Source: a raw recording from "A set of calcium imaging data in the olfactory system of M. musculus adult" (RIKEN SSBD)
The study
The authors use in vivo two-photon GCaMP imaging of sensory neuron cell bodies, their axon terminals in olfactory bulb glomeruli, and mitral/tufted cells, comparing activity during nasal airflow and during odors at several dilutions.

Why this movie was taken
It is one of many recordings in that comparison; here the stimulus is an increase in nasal airflow (rates unknown) under artificial sniffing, one cycle per 0.6 s (inferred). The field is olfactory bulb glomeruli, with signal probably from mitral/tufted cell dendrites (inferred); GCaMP variant and mouse line are not given. Both panels show the same 437 x 24 µm strip, 0.66 µm per pixel. Top: GCaMP fluorescence in gray, brighter when calcium rises. Bottom: dF/F against the mean of 36-41 s; black no change, red +30%, yellow +80%, white +150% or more, blue -25%, cyan -50%. Frames are 0.106 s apart, each the mean of 3 scans, covering 36.0-63.8 s of a 70 s recording. Stimulus times are not recorded; onset near 43 s is inferred from other trials of the series, and the end is unknown. There is no breathing trace, motion or bleaching correction, or detector offset subtraction; the bottom panel is blurred (4 µm). The narrow strip may show only part of each glomerulus.

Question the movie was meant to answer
Does calcium signal in these glomeruli change when nasal airflow is increased, and if so where, when and in which direction?

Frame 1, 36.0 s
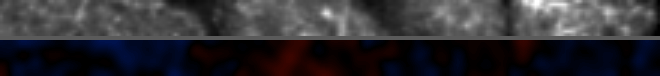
The strip crosses the glomerular layer of the olfactory bulb, where sensory axons from the nose meet mitral and tufted cell dendrites. Each glomerulus gathers axons from sensory neurons expressing the same odorant receptor. Their glutamate excites the dendritic tufts, while periglomerular and short-axon cells restrain both the axon terminals and the tufts. GCaMP here probably reports calcium in those tufts, so it can rise with excitation or fall when inhibition cuts ongoing activity. In other work, many olfactory sensory neurons also respond to mechanical force, so stronger airflow alone may drive some glomeruli. Airflow could also carry trace odors, and this recording cannot separate the two.

About four territories of mottled neuropil, roughly 70-130 µm long, are separated by dark gaps, probably periglomerular cell borders or vessels; the longest could contain two glomeruli. The fourth has the brightest resting signal, which may reflect more indicator or more tonic activity.

The circuit is at baseline under regular artificial sniffing. The second glomerulus sits slightly above its own mean and much of the first slightly below. Such small offsets could be sniff-locked fluctuation, spontaneous activity or noise, and one frame cannot tell which.

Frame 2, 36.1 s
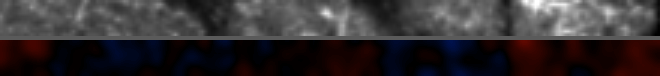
The glomeruli remain at baseline, but calcium is starting to rise in the fourth glomerulus and at the outer end of the first territory. The fourth turns from about 1% below its mean to 4% above it across most of its neuropil, while the outer half of the first climbs to about 2% above. The inner part of the first and the third stay slightly below their means, and the second, raised a moment ago, is subsiding.

A change that fills one glomerulus at once is more like a shared input to its tufts than independent noise, so this could be the opening of a response to the artificial sniff. The second is falling while the fourth rises, which would fit different delays between the sniff and each glomerulus. These are changes of a few percent between two frames, so they would have to recur with the 0.6 s cycle to show sniff drive; a small focus shift could also contribute.

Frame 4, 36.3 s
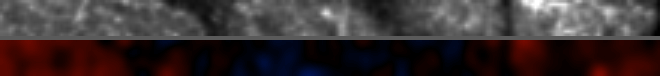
Tufts in the outer two-thirds of the first territory now rise together, probably as a small burst of baseline activity. Calcium signal there was mixed at 36.1 s, then spread inward from the outer end over the next two frames to roughly 8-10% above its mean. The fourth glomerulus stays modestly raised at about 5-6%, while the second dips slightly and the third hovers near its mean.

A rise that builds across a shared stretch of neuropil is harder to explain by independent noise, and the neuropil landmarks barely move, so sideways motion is an unlikely cause. The innermost part of the first rises only 2-3%, perhaps because its tufts receive weaker input; no gap in the neuropil separates it, so this alone does not show a second glomerulus.

Airflow has probably not yet increased, so one possible cause is receptor input from the ongoing artificial sniff, relayed to some glomeruli more than others. That predicts a fall and a repeat about 0.6 s later; spontaneous activity need not keep that rhythm.

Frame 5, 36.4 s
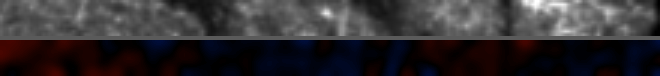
The small baseline rise is already subsiding. In the first territory it has weakened to about half and broken into patches, staying clearest at the outer end where it began. The fourth glomerulus falls back to about its mean or just below, except for a faint remnant at its edge facing the third. The second stays slightly low and the third is marginally raised, so a gain change shared by the whole strip is unlikely.

A joint fall in two separated territories fits the end of a shared sniff-driven input, with calcium being cleared from the tufts. The fourth turned over first and the first territory is following about 0.1 s behind, so the same sniff may reach them with different delays. The fall is quick for many GCaMP variants, but it is only a few percent, and the neuropil stays in place, which leaves a focus change rather than sideways motion as the main alternative. Sniff-locking would predict another rise in the fourth and then the first at about 36.8-37.0 s. Nothing here yet suggests increased airflow.

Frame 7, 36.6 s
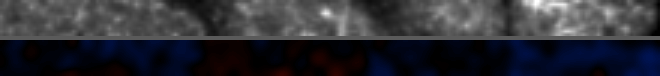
The glomeruli that rose earlier are now in a shared low phase, probably the trough of a sniff-locked baseline rhythm. The fourth dropped first, falling to nearly 5% below its mean across its neuropil by 36.5 s and staying low. The first kept a remnant at its outer end until then and is now also slightly below its mean. The second has weak positive patches, while the third is near or just below its mean.

This resembles 36.0 s, one 0.6 s cycle earlier, when the first was also low and the second slightly high. If so, sensory drive may peak at different times in different glomeruli, or local inhibition may delay some. One repeat is weak evidence, because the offsets are only a few percent. The fourth dims as a whole, without its borders moving, so lateral tissue movement does not account for its fall. The first and fourth should rise again within about 0.3 s.

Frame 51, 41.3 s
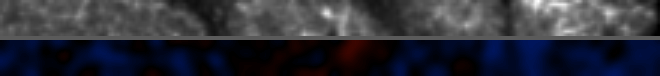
The glomeruli are still at baseline, but their tufts follow a clear sniff rhythm: calcium in the fourth crests about every 0.6 s throughout the last 4.7 s, swinging roughly 5% either side of its mean. The first territory swings a little less and usually crests about 0.07 s after the fourth, as from 40.5 to 40.6 s, although some cycles, such as the latest, are weak. The second has a fainter rhythm of 1-2%, peaking about 0.3 s after the fourth. At 41.3 s the first and fourth are again in their low phase and the second is weakly raised.

So the earlier small rises were largely sniff-driven. The fourth brightens as a whole rather than at opposite edges, which argues against lateral motion, though a rhythmic focus change could contribute. Different delays could reflect receptor type, airflow path or local inhibition.

The third behaves differently. Its calcium rises to about 7-8% around 36.9-37.8 s, for about a second and without keeping to the sniff, then drifts back, so it is probably spontaneous or driven by slower local input. No territory shows a lasting shift that would suggest stronger airflow.

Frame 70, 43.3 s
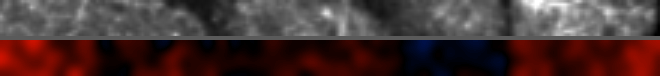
The glomeruli may be starting to respond to stronger airflow: calcium at the outer end of the first territory jumps from near its mean at 43.2 s to roughly 15-20% above it at 43.3 s, about twice its largest baseline swing. Stronger synchronous glutamate release from sensory axons could open calcium channels in the tufts this quickly. The inner half has risen only about 5% so far.

The second glomerulus changed first. Its crest at 43.0-43.1 s comes at its usual point in the sniff but reaches about 9%, twice its earlier peaks, and is now fading. The fourth peaked at an ordinary 6% near 42.9 s, dipped, and has now jumped to about 10%, so airflow is perhaps amplifying an existing sniff rhythm in all three. Their staggered timing could reflect different receptor thresholds, input delays or local inhibition.

The third stays slightly low, arguing against a strip-wide gain change. The neuropil landmarks hold their positions, so lateral motion is unlikely, though a focus shift could contribute. A true response should persist or recur next cycle.

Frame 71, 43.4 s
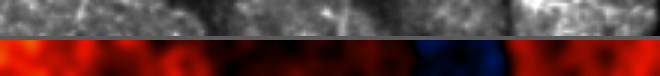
Excitation is building in the first territory, which makes an airflow response more convincing. Calcium at its outer end climbs again, to about 30-35% above its mean, and the inner half, only about 5% raised at 43.3 s, now joins at roughly 15%. The signal persists, grows and exceeds the baseline swings, as expected if sensory axons are releasing more glutamate onto the tufts and GCaMP is still accumulating calcium. The neuropil landmarks hardly move, so sideways motion is unlikely to explain it, though a focus shift could contribute.

The inner half follows within about 0.1 s and less strongly, which fits one glomerulus with uneven drive, or two with similar input.

The fourth also climbs, to about 17%, three times its usual crest and strongest toward its outer border, so it is joining the response. The second has stopped fading and holds about 5% above its mean, where its low phase would normally return it to baseline. The third stays slightly low; local inhibition could hold it there, but the dip is still within its baseline range.

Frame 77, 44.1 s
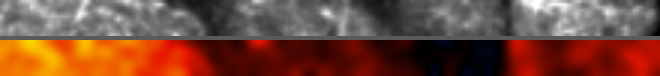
The first territory now shows a convincing sustained excitation, rising in sniff-timed steps. Calcium climbs until about 43.6 s, pauses with a slight sag at 43.8 s, then climbs again to about 60% above its mean across the outer half, with patches near 70-80%, by 44.1 s. The second climb begins about one 0.6 s cycle after the first, so each sniff probably adds glutamate input before tuft calcium and GCaMP have recovered. The inner half rises less, to about 40%, but grades smoothly into the outer half, leaving one or two glomeruli unresolved.

The second and fourth are also excited, more weakly. The second peaks near 19% at 43.7 s and sinks only to about 12%. The fourth swings from 18% at 43.5 s to 6% at 43.7 s and back to 18%, so even its troughs now lie above baseline, where they used to be about 5% below. Each therefore carries a modest sustained rise beneath its sniff rhythm. Their opposite phases suggest different input delays or local inhibition. The third climbs out of its slight dip to about its mean, so it shows neither sustained excitation nor suppression.

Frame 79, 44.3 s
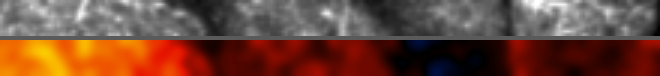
The first glomerular territory is reaching the crest of its second sniff-timed step, with tuft calcium entry and clearance now roughly balanced. Its outer half edges up to about 63% above its mean at 44.2 s, with the strongest patches near 80%, and eases slightly at 44.3 s, about one 0.6 s cycle after the 43.6 s crest. The inner part loses a little more in proportion, probably because those tufts receive weaker input, although focus could affect an edge. Most of the signal remains, so the sustained excitation holds.

The fourth is past its peak, dropping from about 18% toward 10%, while the second brightens weakly but broadly to about 14%. Both fit their previous cycle, since the fourth was also falling and the second nearing its peak about 0.6 s earlier. Their opposite directions support different sniff phases, set perhaps by receptor input delay or local inhibition, over one shared gain change. The third has only shifting, weakly negative patches, which do not amount to suppression.

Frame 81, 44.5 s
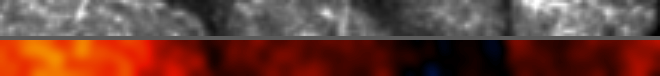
Calcium is now being cleared from the first territory's tufts faster than it enters, probably in the gap between sniff-driven volleys. Its outer half falls from about 58% above its mean at 44.3 s to 47% at 44.5 s, a loss slow enough for GCaMP unbinding. The fall comes one 0.6 s cycle after the 43.8 s sag, but is deeper, so clearance or local inhibition may be gaining on the receptor input. A renewed climb by about 44.7 s would support continued sniff drive. The inner part loses proportionally more, falling from 37% to 27%, as expected where drive is weaker.

The second fades slightly after its peak, on its earlier schedule, but stays about 11% above its mean. The fourth bottoms at 44.4 s, still about 6% above its mean, and starts to recover. The third's broad, weak dip at 44.4 s is mostly gone one frame later, too brief to show inhibition. The fourth and third recover while the first keeps falling, so a strip-wide gain change cannot explain its decline.

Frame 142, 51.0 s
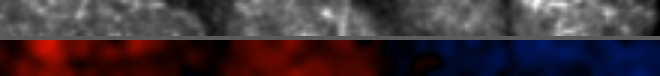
The first territory's excitation has adapted strongly without ending. Calcium climbed again to a third crest of about 59% at 44.7 s, as continued sniff drive predicted, then fell cycle by cycle to about 29% at 46.5 s. Since about 47 s the outer half has averaged roughly 15% above its mean, swinging between about 5% and 24%, and the inner half still averages 7-10%. A quick decline followed by a long plateau suits adapting receptor neurons, synaptic depression or growing local inhibition. In other work, mitral cells likewise adapt during continuous odor (PMC5719977).

The other responses fade too. The fourth's cycle mean, about 11% near 44 s, is back at baseline by 51 s, so it now swings between about +3% and -6%; the second still averages about 4-5% above its mean. In the latest cycle the fourth is highest near 50.6 s, the first around 50.7-50.8 s and the second at 51.0 s, the same order as at the start, so each glomerulus probably keeps its own input delay or inhibitory timing.

The third rose to about 12% around 45.2 s for just over a second and to about 9% near 50.1 s. These slow rises do not keep to the sniff, so they resemble its baseline events more than an airflow response.

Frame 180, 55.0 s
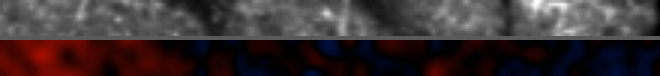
The first territory's tufts are still excited once per cycle, but calcium now nearly clears between sniffs. Its outer half averages about 8% above its mean; it falls from about 15% at 54.3 s to near baseline at 54.7 s and recovers to about 12% by 55.0 s, while the inner part averages only 2-3% and dips slightly below its mean. At 51.0 s the outer half stayed above baseline throughout. The swing remains larger than before the response, so airflow may still be raised with adapted input, or the response may be fading after it ended.

The third glomerulus produced the largest change elsewhere: calcium rose as a unit to about 20% above its mean at 52.1 s and was gone by 52.7 s. It filled the third up to its borders and lasted longer than a sniff, with no matching rise in its neighbours. That makes a strip-wide artefact unlikely and suggests a spontaneous burst in its own tufts or a slower local input.

The fourth peaks near 54.9 s, the first near 55.0 s and the second around 54.6 s, preserving their order. The fourth still rises slightly above its mean at each crest, so it has not simply bleached.

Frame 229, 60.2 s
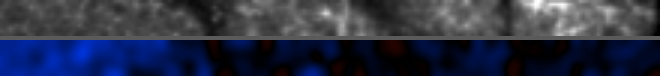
The first territory has passed from excitation to a calcium level below its pre-stimulus baseline. Its tufts still crested about 9% above baseline at 55.5 s, then lost calcium over about a second, crossing baseline near 55.8 s and reaching 13% below by 56.5 s. Through the latest cycle the outer half stays about 9-17% low and the inner half about 7-12%. The abrupt start suggests that the airflow step ended near 55.5 s, leaving adapted receptor neurons, depleted synapses or lingering inhibition to cut tonic drive. Inhibition outweighing input that is still raised would also fit.

Artificial sniffing evidently continues: the fourth and first are highest near 59.6-59.7 s, and the second follows later, as before. The fourth has also slipped, its cycle mean now about 5% low since about 56 s, while the second lies only 1-2% below its mean. The third rose briefly by 6-12% near 55.8, 57.2 and 58.8 s, off the sniff rhythm, so its slow events continue. Strip-wide bleaching cannot easily explain the deep, sudden loss, and the stable landmarks argue against sideways motion. Local focus drift, or extra blood absorbing light over the previously active glomerulus, remains possible.

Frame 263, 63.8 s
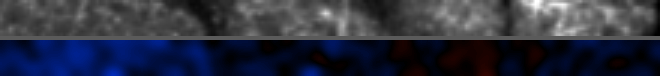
The first territory's tufts remain below their pre-stimulus calcium level to the movie's end, so its excitation has given way to a deficit lasting about 8 s. They stay roughly 10-16% low in the outer half and 8-12% low in the inner half through the latest cycle, deepest near 63.6 s. Averaged over whole sniffs, the deficit is about 13-14%, as deep as at 60.2 s, so there is no sign of recovery. A long undershoot, slow bleaching, or focus or blood-volume change could all hold it there. The small upturn at 63.8 s is only the usual sniff crest.

The third glomerulus rises as a unit to about 7% above its mean by 63.4 s and is back at or below it by 63.7 s. Its slow events have not kept to the sniff, so this is probably more spontaneous activity. The fourth sinks about 10% at 63.5-63.6 s and then recovers in its sniff rhythm, with its cycle mean still about 5% low, and the second stays 2-3% below its mean.

The strong, biphasic change is therefore confined to the first territory. The second and fourth showed weaker rises near onset that faded, the fourth ending slightly low, and the third showed no airflow-timed change.

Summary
Receptor axons drive mitral/tufted dendritic tufts within each glomerulus while local interneurons restrain them; GCaMP here probably reports tuft calcium. From 36.0 to about 43 s, the fourth, first and second territories swung by a few percent every 0.6 s, so artificial sniffing was already driving them, while the third showed slower rises unrelated to the sniff. At 43.0-43.4 s the sniff crests of these three grew. The first territory was excited most, climbing in 0.6 s steps to about 63% above its mean across its outer half at 44.2 s, with another crest near 44.7 s. It then decayed quickly to about 29% at 46.5 s and more slowly to about 8% by 55 s. The second and fourth rose by about 11% averaged over the sniff and faded, the fourth by about 51 s and the second more slowly. From 55.5 s calcium in the first fell within about a second to 13% below baseline and stayed roughly 9-17% low to 63.8 s. This step probably marks the end of increased airflow: in a companion amyl acetate recording of the same field, the first territory's response also collapses from about 55.3 s.

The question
Yes for a change at the inferred time, only partly for its cause. Calcium in the first territory rises from 43.3 s, peaks around 44.2 s, adapts, and drops below baseline from about 55.8 s. The second and fourth show smaller, decaying rises, and the fourth ends about 5% low. The third shows no change tied to the stimulus: its brief rises, the largest about 20% at 52.1 s, are scattered through the movie and also occur at other times in the odor recording.

Trace odor is a real concern for the first territory, because amyl acetate excites it far more strongly, by over 80%. The second and fourth are not excited by amyl acetate, so leftover amyl acetate cannot easily explain their rises, which fit airflow better. In other work, about half of glomeruli show airflow responses in receptor axons and about 80% in mitral cell dendrites (reviewed in PMC13116878). This is one airflow trial without logged stimulus times, and the strip may miss parts of each glomerulus. Repeats with logged, filtered airflow would settle timing and cause.

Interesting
First, the deficit develops within about a second and lasts about 8 s without visible recovery. It also follows the amyl acetate response, at a similar depth of about 12-15% even though that excitation was much larger. So its depth does not scale with the preceding excitation, as if tonic calcium were withdrawn to a floor. Adapted receptor neurons or lingering inhibition could do this. I am confident in the drop, less in its cause; a local blood-volume or focus change remains possible. Varying step duration, imaging a calcium-insensitive fluorophore alongside, and blocking GABA receptors would test this.

Second, the first territory's sustained response fades while sniff-timed pulses survive, at about 1.4 times their earlier size. Sustained and phasic drive may therefore adapt differently. Confidence is moderate. Imaging receptor axon terminals and tufts together would show whether the loss arises in the nose or the bulb.

Third, glomeruli peak in a repeatable order within the sniff: the fourth, then the first about 0.05-0.1 s later, then the second about 0.3 s after the fourth. The odor recording shows the same order at baseline, but during amyl acetate the first moves slightly ahead of the fourth, so the delays are not fixed. Each territory brightens as a whole and the tissue shifts sideways by less than 0.1 µm, so lateral motion is an unlikely cause, though rhythmic focus change is not excluded. Confidence in the order is good, in its origin (receptor sensitivity, airflow path or inhibition) low. A recorded sniff trace and changed cycle length would test it.

